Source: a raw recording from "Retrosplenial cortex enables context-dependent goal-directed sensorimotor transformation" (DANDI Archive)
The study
Thirsty head-fixed mice learn to lick for water within 1 s of a 3 ms deflection of one whisker, but only while one of two background noises plays (alternating every 20 trials); licking after a 10 ms tone is always rewarded. The authors study how context changes cortical activity between sensation and movement.

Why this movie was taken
One of many sessions; not chosen for content, so it may be uneventful. Awake female mouse PB174, left dorsal cortex through the cleared skull, widefield jRGECO1a (brighter: more neuronal population calcium; blood volume also alters brightness). Mouse line inferred. One dF/F panel, each pixel's 25th percentile subtracted, -2.5% (black) to +7.3% (white); no haemodynamic, motion or bleaching correction. Anterior right, lateral up, midline at bottom; top right corner outside the brain. Pixels 27.8 µm; 0.15 s per frame (15 raw frames averaged), 0-29.85 s. Whisker-rewarded brown noise. Whisker deflections 2.9, 9.5, 29.2 s (first licks ~3.4, 10.2, 29.6 s); tone 19.9 s (lick ~20.3 s); all with water; other movements unlisted. Approximate atlas positions (x,y %): whisker S1 (36,42), S2 (34,26), auditory (26,18), tongue/jaw S1 (61,41), tongue/jaw M1 (74,52), anterolateral motor (80,66), whisker M1/M2 (70,81), retrosplenial (43,90).

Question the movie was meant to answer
Does cortical fluorescence change around stimuli and licking, where and when?

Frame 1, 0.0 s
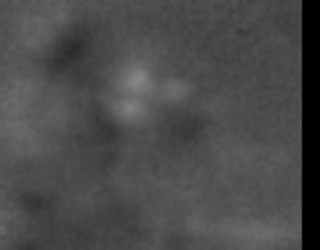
The system is the left dorsal cortex of an awake, thirsty mouse. Its populations of neurons carry jRGECO1a, which brightens as calcium enters spiking cells, so each pixel pools many cell bodies and a great deal of neuropil. In rodents, a whisker deflection normally travels through brainstem and thalamus to the contralateral whisker S1, then within tens of milliseconds to S2 and whisker motor cortex; licking engages tongue and jaw sensory and motor areas. The task inserts a rule between these stages: the same brief deflection earns water only under one background noise, here the rewarded one. At 0.15 s per frame, the earliest cortical relay will largely blur together, but slower spread toward licking areas should be resolvable.

Now, about 3 s before the first deflection, most of the cortex sits near its low baseline. Activity is nevertheless patterned: two modest foci lie at and just anterolateral to whisker S1, with a weaker one toward tongue/jaw S1, while the auditory region and a patch medial to tongue/jaw S1 are relatively low. With no listed stimulus, the foci probably reflect spontaneous activity or self-generated whisker or face movement. Without haemodynamic correction, blood volume could contribute, particularly to the dark patches.

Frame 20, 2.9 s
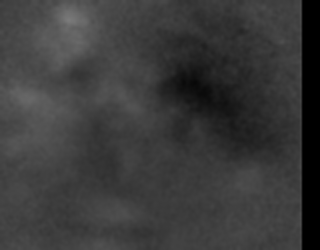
Before any stimulus, the cortex is already highly active on its own, passing through distinct regional states that each last roughly half a second. A posterior population, probably visual cortex, brightens by 0.5 s. From 0.9 to 1.2 s a wide band from anterior whisker cortex through tongue/jaw S1 into tongue/jaw M1 and toward anterolateral motor cortex falls to the bottom of the display range. By 1.5 s most of it has rebounded and calcium is high across medial cortex, from beside whisker S1 toward whisker M1/M2; this is gone by 2.0 s. The medial territory probably includes limb and trunk areas, so an unlisted body movement is a plausible cause, as is spontaneous activity. At 2.1-2.4 s probable snout or anterior whisker cortex and tongue/jaw S1 brighten together, perhaps with face movement.

The orofacial dip returns more weakly at 2.9 s. A synchronised pause in spiking there is plausible; its rapid onset and recovery make slow blood-volume change a less complete explanation than I suggested earlier, though motion remains possible.

Whisker S1 shows no clear response at the deflection, probably because this frame holds little post-stimulus time. Any evoked response must be judged against these large fluctuations.

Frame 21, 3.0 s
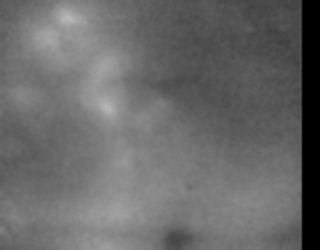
The whisker deflection has now reached cortex. Calcium rises in a compact spot at whisker S1 and in a second, softer patch just lateral at S2, joined into one band, where a frame ago both areas were unremarkable. This fits thalamic drive to the barrel column of the deflected whisker plus S1-S2 exchange, though both light up within one 0.15 s frame, so their order is unresolved.

Two foci near auditory cortex also strengthen. One was already visible before, so this may combine ongoing activity with a response to sound from the stimulator.

Medial cortex, including whisker M1/M2, brightens more diffusely. Sensorimotor spread, whisking or arousal could each contribute, since similar medial activity appeared without a stimulus at 1.5 s. Tongue/jaw S1 and M1 recover from their dip but remain among the dimmer regions: about 0.4 s before the first lick, the sensory response is clear while orofacial areas show no focal activation.

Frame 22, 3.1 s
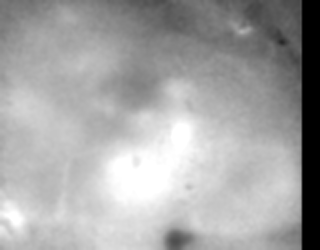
Within about a quarter-second of the deflection, the cortex has moved from a local whisker response to a near-global surge, strongest outside the whisker map. Calcium exceeds the display range in a large patch medial to whisker S1, probably hindlimb/trunk cortex, and in a compact focus just medial to tongue/jaw S1, probably forelimb S1. This pattern suggests that the animal is moving or bracing its body, with feedback from the limbs and motor drive both possible; no body movement is listed.

Whisker S1 no longer stands out from its raised surroundings, so the sensory focus was brief in relative terms. Whisker M1/M2 and other frontal cortex brighten broadly, and tongue/jaw S1 gains a softer focus, while tongue/jaw M1 rises without a distinct peak. With the first lick still about 0.3 s away, this may include lick preparation, but body movement or arousal could explain much of it. Sharp bright-and-dark edges along the margins indicate brain motion, which may inflate the surge.

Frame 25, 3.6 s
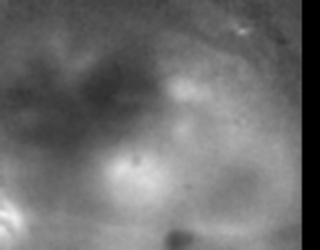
Around the first lick (~3.4 s), the near-global surge breaks up and activity retreats into body and orofacial sensorimotor cortex. Posterior and lateral populations quiet first: whisker S1, S2 and their neighbours fall sharply by 3.3 s and reach or dip slightly below baseline by 3.6 s. Such a fast fall suggests that spiking dropped abruptly, perhaps through inhibition after the surge, although motion and blood volume could deepen it.

Meanwhile, the probable limb areas stay saturated at 3.3 s, then the forelimb focus fades quickly and the hindlimb/trunk patch more slowly, as if a brief body movement were ending. Tongue/jaw S1 brightens further at 3.3 s, close to lick onset, and then declines less than forelimb S1, which it now outshines. This fits tongue and jaw feedback, with motor drive also possible. Tongue/jaw M1 stays broadly raised without its own peak, and cortex near anterolateral motor and whisker M1/M2 is comparatively dim, so no distinct frontal lick command is resolved here.

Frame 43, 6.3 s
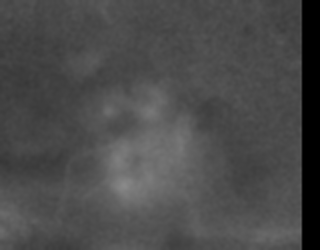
The cortex holds a sustained orofacial and body state after the first lick, then leaves it in two steps. Tongue/jaw S1 stays a distinct focus through 5.0 s, with frontal cortex, including tongue/jaw M1, broadly raised. Both fall sharply by 5.4 s, when a tiny bright anterolateral spot, probably a motion artefact, also disappears. This fits a bout of licking and drinking that ended between 5.0 and 5.4 s, although later licks are unlisted.

The probable limb areas follow a different course. Hindlimb/trunk cortex rebrightens at 4.2 s, about 0.8 s after the first lick, and forelimb S1 at 5.0 s; both remain moderately active at 5.8 s and fade by 6.3 s. The body movement I thought was ending at 3.6 s therefore probably continued or recurred beyond the lick bout.

Cortex just anterior to whisker S1 stays near its baseline for most of the bout, as does posterior cortex, which could reflect inhibition, blood volume or simply the end of the surge. Whisker S1 itself is not held down: a compact spot brightens there at 5.0-5.1 s, almost as strongly as after the deflection, with no stimulus listed. Whisking or whisker contact with the spout during drinking is a plausible cause.

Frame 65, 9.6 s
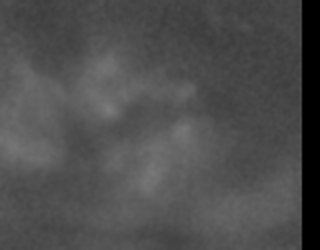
The second deflection (9.5 s) has probably just reached cortex: calcium rises in a compact spot at whisker S1 and a softer patch at S2, joined into one band as on the first trial. The response is modest, and whisker S1 alone brightened as much without a stimulus at 8.6 and 8.9 s, so the spot by itself is weak evidence; it is the S1-S2 pair, repeated from the first trial, that supports a whisker-evoked response. Whisker M1/M2 is only diffusely raised, and tongue/jaw cortex has no strong focus about 0.6 s before the lick.

Before this, cortex again moves through spontaneous states. Cortex anterior to whisker S1 brightens at 6.9 s, perhaps with snout or whisker movement. Probable visual cortex dominates at 7.4-8.0 s, while part of the whisker and medial territory dips, then weakens.

At 9.0 s, probable hindlimb/trunk cortex flares with broad medial and frontal brightening, and tongue/jaw S1 forms its own focus at 9.2-9.3 s; all are largely gone by 9.6 s. This resembles the 3.1 s surge but precedes the deflection and the listed lick by about a second, so a body and orofacial episode needs no whisker input. Unlisted movement, including a small tongue or jaw movement, or arousal is likelier.

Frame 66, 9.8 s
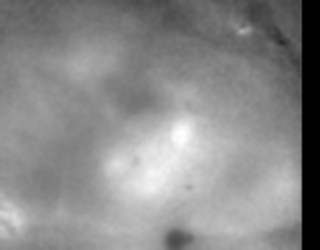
A near-global cortical surge again follows the brief whisker response, with the strongest activity in probable body cortex. Within one frame of the whisker S1-S2 response, calcium climbs sharply in a compact focus at probable forelimb S1 and across a larger hindlimb/trunk patch. Both were faintly raised at 9.6 s, so the surge may build on ongoing activity. Whisker S1 has lost its distinct spot within the raised background, and its anterior neighbour is relatively dim; a softer focus persists laterally, between S2 and auditory cortex.

The same pattern at a similar delay on the first trial makes a deflection-triggered body reaction or arousal more likely, although the 9.0 s surge shows that body cortex can flare without the stimulus. Frontal cortex, including whisker M1/M2, rises broadly, but tongue/jaw M1 has no separate peak about 0.4 s before the lick. Lick preparation may contribute without being separable from body movement. Sharp marginal contrasts suggest brain motion, so the global amplitude is less trustworthy than the regional pattern.

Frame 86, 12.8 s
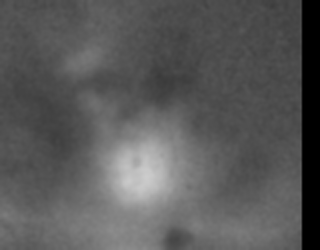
The surge peaks at 9.9 s and tongue/jaw S1 is already part of it: a compact, very bright focus appears there 0.2-0.3 s before the first lick is registered (10.2 s), while forelimb and hindlimb/trunk cortex exceed the display range. Spout contact therefore cannot have started this focus. Tongue and jaw movement before contact, motor drive or preparation are the candidates. As forelimb S1 fades from 10.2 s, the orofacial focus persists amid raised frontal activity, strong until about 11.0 s and weak until about 12.0 s, so the bout probably lasted about as long as the first.

Whisker S1 returns to baseline by 10.2 s, and S2 and the cortex just anterior to whisker S1 go slightly below it until about 11.3 s, then recover by 11.7-12.3 s. Inhibition could contribute, as could blood volume or motion.

Probable hindlimb/trunk cortex dims by 10.8 s, rebounds by 11.1 s, exceeds the display range near 12.5 s and is lower now. Its rebound about 0.8-0.9 s after the first lick on both trials suggests postural adjustment around or after drinking. A patch near auditory cortex also brightens by 12.3 s without a listed tone, so it may be spontaneous or driven by incidental sound.

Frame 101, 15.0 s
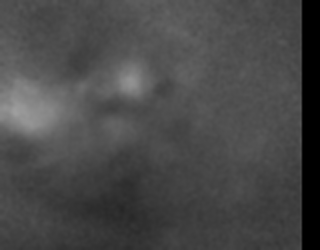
The cortex leaves its body-dominated state and enters a posterior one, with no listed stimulus. Probable hindlimb/trunk cortex first flares once more at 12.9-13.1 s, joined by whisker S1, S2 and cortex toward the auditory area, then loses most of its signal by 13.4-13.5 s, consistent with a last postural movement ending. A patch at whisker S1 is still visible at 13.2 s as the body areas fade, so a local signal there again occurs without a deflection; self-generated whisking could cause it.

Probable visual cortex then takes over: a small focus at 13.5 s expands by 14.3 s and persists, as in the earlier episodes at 0.5 and 7.4-8.0 s. This may be visual input or a recurring spontaneous state. Cortex around tongue/jaw S1 joins it moderately at 14.3-14.7 s and fades by 15.0 s, so a focus there is not specific to the listed licks, although unlisted licking or face movement remains possible.

Now a compact population between S2 and tongue/jaw S1, perhaps snout or anterior whisker cortex, is active, while medial cortex falls below its usual low level. Reduced spiking or blood volume could explain that dip.

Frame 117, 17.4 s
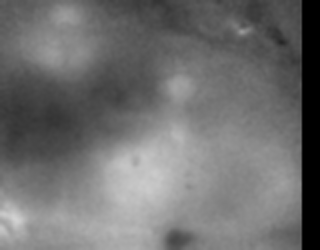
With no stimulus due, the cortex drops into a deep, brief silence, flickers through smaller regional states, then enters a body and frontal surge. At 15.3 s calcium collapses within one frame across medial, limb and whisker S1 cortex, much of it to the bottom of the display range, while a remnant of probable visual cortex stays active. Whisker S1 and retrosplenial cortex are back by 15.5 s, hindlimb/trunk cortex and a frontal band one frame later, and medial cortex is moderately raised by 15.6-15.8 s. This speed favours a synchronised pause and restart of spiking, as in the down states of quiet wakefulness (PMC5444901), over slow blood-volume change.

Probable snout or anterior whisker cortex flares alone at 16.1 s. Posterior cortex then goes silent in turn: it dips at 16.4 s, reaches the display floor over a wide area at 16.8 s, and a patch toward whisker S1 stays there until 17.3 s.

By 17.4 s probable hindlimb/trunk cortex is brightest, frontal cortex is raised, and a focus marks lateral tongue/jaw S1, so unlisted licking or face movement is likely. Forelimb S1 is weaker than in the deflection-linked surges. Cortex near the auditory area also brightens without a listed tone. Motion probably shapes the sharp marginal contrasts. This flare weakens the link I drew between body surges and deflections.

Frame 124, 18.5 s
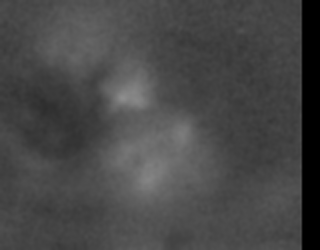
The broad body and frontal surge breaks up into more local sensorimotor activity. Tongue/jaw S1 sharpens through 17.7 s, then loses its focus by 18.0 s as frontal cortex returns near baseline, fitting a brief face movement or unlisted licking.

Probable hindlimb/trunk cortex stays active and flares again at 18.1 s, joined by forelimb S1 and a weak far-frontal patch, then largely fades by 18.5 s. This suggests a second, shorter limb or postural movement, with feedback and motor drive both possible. The sharp marginal contrasts are mostly gone by 18.0 s, so brain motion explains this local flare less well than the earlier global surge.

Cortex at the anterolateral edge of whisker S1 brightens faintly at 18.3 s and clearly by 18.5 s, without a deflection; self-generated whisking or snout contact is plausible. Posterior cortex beside it remains low, from reduced spiking or blood volume. About 1.4 s before the tone, frontal and tongue/jaw areas are quiet.

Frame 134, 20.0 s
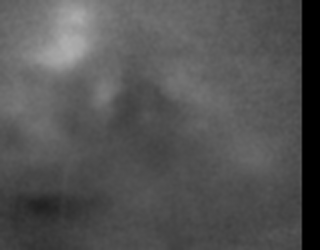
The tone at 19.9 s has probably just reached auditory cortex. Calcium there fills in to a strong patch reaching posteriorly, the brightest area in view, while whisker S1 shows only a small weak spot, without the S1-S2 band that followed both deflections. Thalamic drive to sound-responsive cells fits, but two auditory foci joined by an arc were already active at 19.5-19.6 s, so the tone probably adds to ongoing activity.

Before this, cortex passed through a deep pause and rebound. Posterior and medial cortex, probably visual and retrosplenial, fell to the display floor by 18.9-19.2 s and largely recovered by 19.5 s. A synchronised silence followed by reactivation is plausible; blood volume or motion may deepen it. Probable snout or anterior whisker cortex then flared at 19.6 s, before the tone, and is now dim.

About 0.3 s before the lick, frontal and tongue/jaw cortex is only weakly raised, and limb cortex is quiet.

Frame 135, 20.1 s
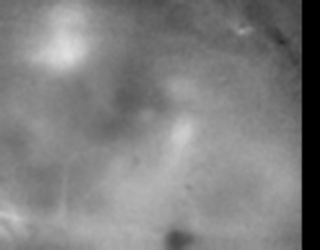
The tone response grows in auditory cortex while a broad surge recruits body and frontal cortex, about 0.2 s before the lick. Calcium rises further in the auditory patch, now near the top of the range and still the brightest area, which strengthens the case for a tone-evoked response on top of ongoing activity. Unlike whisker S1 in the earlier surges, it keeps its focus.

Within this one frame, probable forelimb S1 gains a compact focus, and hindlimb/trunk, medial and frontal cortex brighten diffusely. A similar surge at a similar delay followed both deflections, so it is not specific to whisker input; body movement, arousal or lick preparation shared by the trials is more likely. Here hindlimb/trunk cortex is weaker, perhaps because the movement is smaller. Whisker S1 and its anterior neighbour stay relatively dim.

A soft focus lies at the lateral side of tongue/jaw S1, but tongue/jaw M1 has no separate peak. Sharp marginal contrasts again suggest brain motion, which could inflate the global rise.

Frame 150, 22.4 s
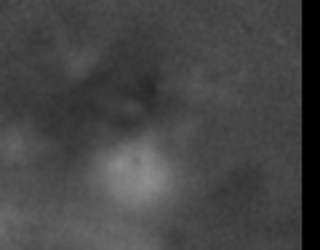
After the tone, the cortex passes from a brief auditory response into licking, then into the body-dominated state that followed both whisker rewards. Auditory calcium is less than half its peak by 20.4 s, still as a broad patch, and back to baseline by 20.7 s, as expected for a transient sound response. The lateral tongue/jaw S1 focus is already sharp at 20.3 s, with the first registered lick, and persists through 21.9 s, then disappears by 22.4 s as frontal cortex quiets. This fits a licking bout, its motor drive and its sensory feedback; tongue/jaw M1 never forms its own peak.

Probable hindlimb/trunk cortex flares at 20.4 s, dims by 20.9 s, rebounds from 21.2 s, about 0.9 s after the first lick, peaks near 21.5 s and outlasts the orofacial focus. Forelimb S1 sharpens again at 21.9 s. This timing across all three rewards favours posture around drinking.

Cortex just anterior to whisker S1 also dips slightly without a deflection, lowest about 0.6 s after the first lick as on both whisker trials, so those lows need not be whisker-evoked inhibition; licking-related suppression, blood volume or motion could contribute. Whisker S1 itself is not suppressed throughout: a compact spot lights there at 21.9-22.1 s.

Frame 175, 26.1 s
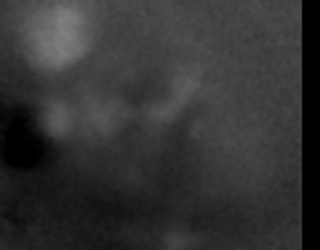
With the drinking movement over and no stimulus due, the cortex returns to spontaneous activity, one regional population giving way to another in about half a second. Probable hindlimb/trunk cortex loses its signal by 22.9 s, consistent with the end of the postural movement. Probable snout or anterior whisker cortex then brightens at 23.6 s, dips at 24.3 s and rebrightens by 25.5 s, perhaps with bouts of whisking or sniffing.

Probable visual cortex dominates again at 23.6-24.3 s, joined at 24.3 s by medial cortex near retrosplenial. Medial cortex falls first, by 24.9 s, and the posterior patch reaches the display floor by 26.1 s. This resembles the pauses at 17.0 and 18.9-19.2 s: synchronised silence is plausible, though blood volume may deepen it.

A broad patch at and posterior to auditory cortex grows from 25.5 to 26.1 s without a listed tone, so a strong focus there is not tone-specific. Frontal cortex stays quiet, with only a weak strip near tongue/jaw S1.

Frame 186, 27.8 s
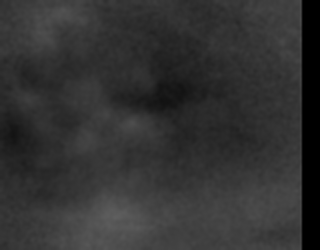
The spontaneous sequence continues with a brief whisker and orofacial episode, this time without a body surge. The posterior population, silent at 26.1 s, returns near baseline by 26.4 s. This rapid release favours resumed spiking over slow blood-volume recovery. Medial cortex brightens with it, while cortex around tongue/jaw S1 dips and the auditory patch fades, nearly gone by 26.7 s.

Activity then shifts to the face and whisker map. By 27.0 s a band runs from posterior cortex through whisker S1 toward tongue/jaw S1, and by 27.2-27.4 s it resolves into moderate, shifting foci near whisker S1 and one at or just anterior to tongue/jaw S1. Self-generated whisking with face or jaw movement is plausible, as is spontaneous activity, so co-activation of these areas requires neither a deflection nor a listed lick.

By 27.8 s the foci have largely faded, and cortex between whisker S1 and tongue/jaw S1 dips. A weak medial patch remains, and frontal cortex is quiet about 1.4 s before the last deflection.

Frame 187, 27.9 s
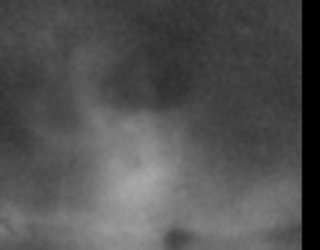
Probable hindlimb/trunk cortex switches on abruptly, with no listed stimulus and about 1.3 s before the last deflection. Within one frame, calcium rises from near baseline to a broad patch medial to whisker S1, centred close to the weak activity left there at 27.8 s. Medial cortex brightens with it, from near retrosplenial forward to whisker M1/M2 and the far-frontal edge. An unlisted limb or postural movement, or arousal, is the likeliest cause, with motor drive and body feedback not separable.

The recruitment is selective: forelimb S1 forms no compact focus, and tongue/jaw S1 and M1 stay dim, so this does not look like licking. Whisker S1 lies at the patch's lateral edge without its own peak. The sharp anterolateral contrasts that mark brain motion in the lick-related surges are absent, so motion explains this rise less well, although blood volume could still add to it.

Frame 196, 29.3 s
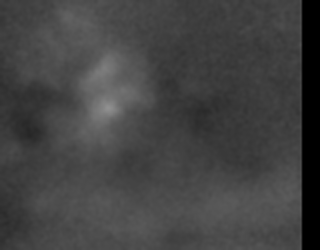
The last deflection (29.2 s) has probably just reached cortex: a compact spot appears at whisker S1 with a softer patch at S2, joined into one band. Whisker S1 was at or below its baseline at 29.1 s. Faint spots did appear there at 28.1 and 28.9 s without a stimulus, but without a matching S2 focus. The same pair now follows all three deflections, is more distinct in those frames than at any other moment so far, and stands out here against quieter surroundings, making a whisker-evoked relay more convincing. Medial cortex is faintly raised, while tongue/jaw S1 and M1 stay dim about 0.3 s before the lick.

Before this, the body surge shrank to a limb-area crescent, its anterior end near forelimb S1, by 28.4 s and had largely faded by 29.1 s, fitting a short movement. Probable visual cortex dropped to the display floor at 28.2 s and recovered by 28.5 s, with more medial cortex lagging. This speed again favours a pause in spiking, although motion or blood volume may contribute. Posterior foci then grew by 29.1 s and are now gone.

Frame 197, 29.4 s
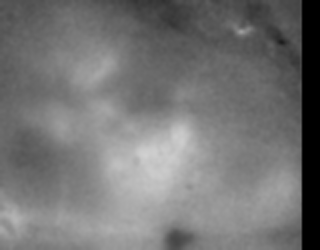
The cortex moves from the local whisker response to a near-global surge within one frame, as after both earlier deflections. Calcium is highest across probable hindlimb/trunk cortex and in a compact focus at probable forelimb S1, while whisker S1 keeps only a faint spot and its anterior neighbour stays relatively dim. S2 keeps its focus, now stronger than at 29.3 s, so in this trial the secondary whisker area stands out of the surge longer than S1; the indicator's decay cannot explain a rise, though the global increase adds to it.

Limb cortex was quiet at 29.3 s, so this surge is less easily explained by ongoing activity than the one at 9.8 s. All three deflections and the tone have now been followed by one at a similar delay, which supports a stimulus-linked reaction, although unlisted surges show it is not exclusive to stimuli.

Whisker M1/M2 and far-frontal cortex rise broadly, but tongue/jaw M1 has no separate peak about 0.2 s before the lick. Lick preparation, body movement and arousal remain inseparable. Sharp marginal contrasts suggest brain motion, which may inflate the global rise.

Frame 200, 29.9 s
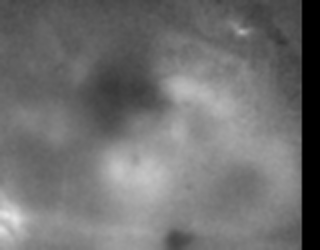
At the first lick (29.6 s), cortex moves from the near-global surge into orofacial and body activity. A compact focus switches on at tongue/jaw S1 within one frame, having been barely raised at 29.4 s, which fits tongue and jaw feedback with motor drive possible. It weakens by 29.7 s, then extends forward as a band toward tongue/jaw M1 by 29.9 s. This is the clearest sign of anterior orofacial recruitment so far, though still without a separate M1 peak.

Probable hindlimb/trunk cortex stays strong through 29.7 s, then declines; forelimb S1 fades sooner. Probable visual cortex brightens only briefly.

The dim territory anterior to whisker S1 spreads back over it and deepens to about baseline. Decay of the earlier calcium may suffice; inhibition, blood volume or motion could contribute.

Across all three deflections, whisker S1-S2 activity precedes the global surge, and tongue/jaw S1 sharpens around licking. Movement and arousal prevent isolating the lick decision.

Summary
The mouse's dorsal cortex turns a brief sensory input into a widespread state tied to movement, on top of vigorous ongoing activity. Each whisker deflection is followed by calcium in whisker S1 and S2 (3.0, 9.6, 29.3 s), fitting thalamic drive and S1-S2 exchange; a related licking task shows the same two foci (PMC8285666). The tone is followed by a stronger auditory patch (20.0-20.1 s), although that area was already active. Within a frame or so, a near-global surge follows, usually strongest in probable hindlimb/trunk and forelimb cortex (3.1, 9.8-9.9, 20.1, 29.4 s). Tongue/jaw S1 sharpens at or slightly before the first registered lick, fitting tongue and jaw movement, with motor drive possible. After the three rewards with enough follow-up, hindlimb/trunk cortex rebounds about 0.8-0.9 s after the first lick, probably with posture around drinking. Between trials, visual, auditory, snout/whisker and body areas take turns over about half a second, broken by abrupt regional silences, deepest at 0.9-1.2 and 15.3 s. Unlisted body surges (9.0, 17.4, 27.9 s) suggest that movement or arousal drives much of this activity.

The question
Partly answered. Fluorescence clearly changes around stimuli and licks, in a repeated order: whisker S1-S2 within about one frame of deflection, a broad body and frontal surge about 0.15 s later, then a tongue/jaw S1 focus (3.1-3.3, 9.9, 20.3, 29.6 s; licks about 3.4, 10.2, 20.3, 29.6 s), while whisker S1 falls. The paired S1-S2 foci are clearer in the three post-deflection frames than anywhere else in the clip, though whisker S1 alone also brightens without a stimulus (5.1, 8.9, 22.1, 28.1 s). Another recording of this mouse repeats the order on two deflections. In a different mouse, under the unrewarded noise, a deflection without a lick raised whisker S1 and S2 with no surge, which ties the surge to movement or reward-driven response, not to touch alone. A calcium-insensitive control mouse showed no focal whisker response and much smaller field-wide steps, but it did not lick, so licking artefacts remain untested. The order of S1 and S2 is unresolved, and tongue/jaw M1 never forms a separate peak. Body movement, motion artefact and blood volume prevent assigning the surge to lick preparation. With three deflections, all rewarded, under one noise, context and the lick decision are untested.

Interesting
1. Cortex just anterior to whisker S1 dips slightly below baseline after the first lick, lowest about 0.6 s later, on both whisker trials and after the tone (4.1, 10.8, 20.9 s). Whisker S1 itself is not held down and can light up during drinking (5.1, 22.1 s). Licking could suppress this neighbouring territory, perhaps snout or anterior whisker cortex. Moderate confidence in the pattern, low in the cause. Test: haemodynamic correction, and recordings from inhibitory cells during spontaneous licks.

2. Whole territories repeatedly drop to or near the display floor: orofacial and frontal cortex (0.9-1.2 s), medial, limb and whisker cortex (15.3 s), and posterior cortex (16.4-17.3, 18.9-19.2, 26.1, 28.2 s), sometimes recovering within 0.15-0.3 s. Synchronised silence, like the down states of quiet wakefulness (PMC5444901), could explain this. Fairly confident that the dips are real, since comparable regional dips occur in other calcium-imaged mice and not over the interior cortex of the control; low confidence that spiking stops. Test: simultaneous electrophysiology and pupil tracking.

3. Hindlimb/trunk cortex rebounds after the first lick (from 4.2, 11.1 and 21.2 s) and outlasts the tongue/jaw focus. It could report postural adjustment or reward-related arousal. Fairly confident in the timing over three rewards, unsure of the cause. Test: body video or paw sensors, with water sometimes omitted.

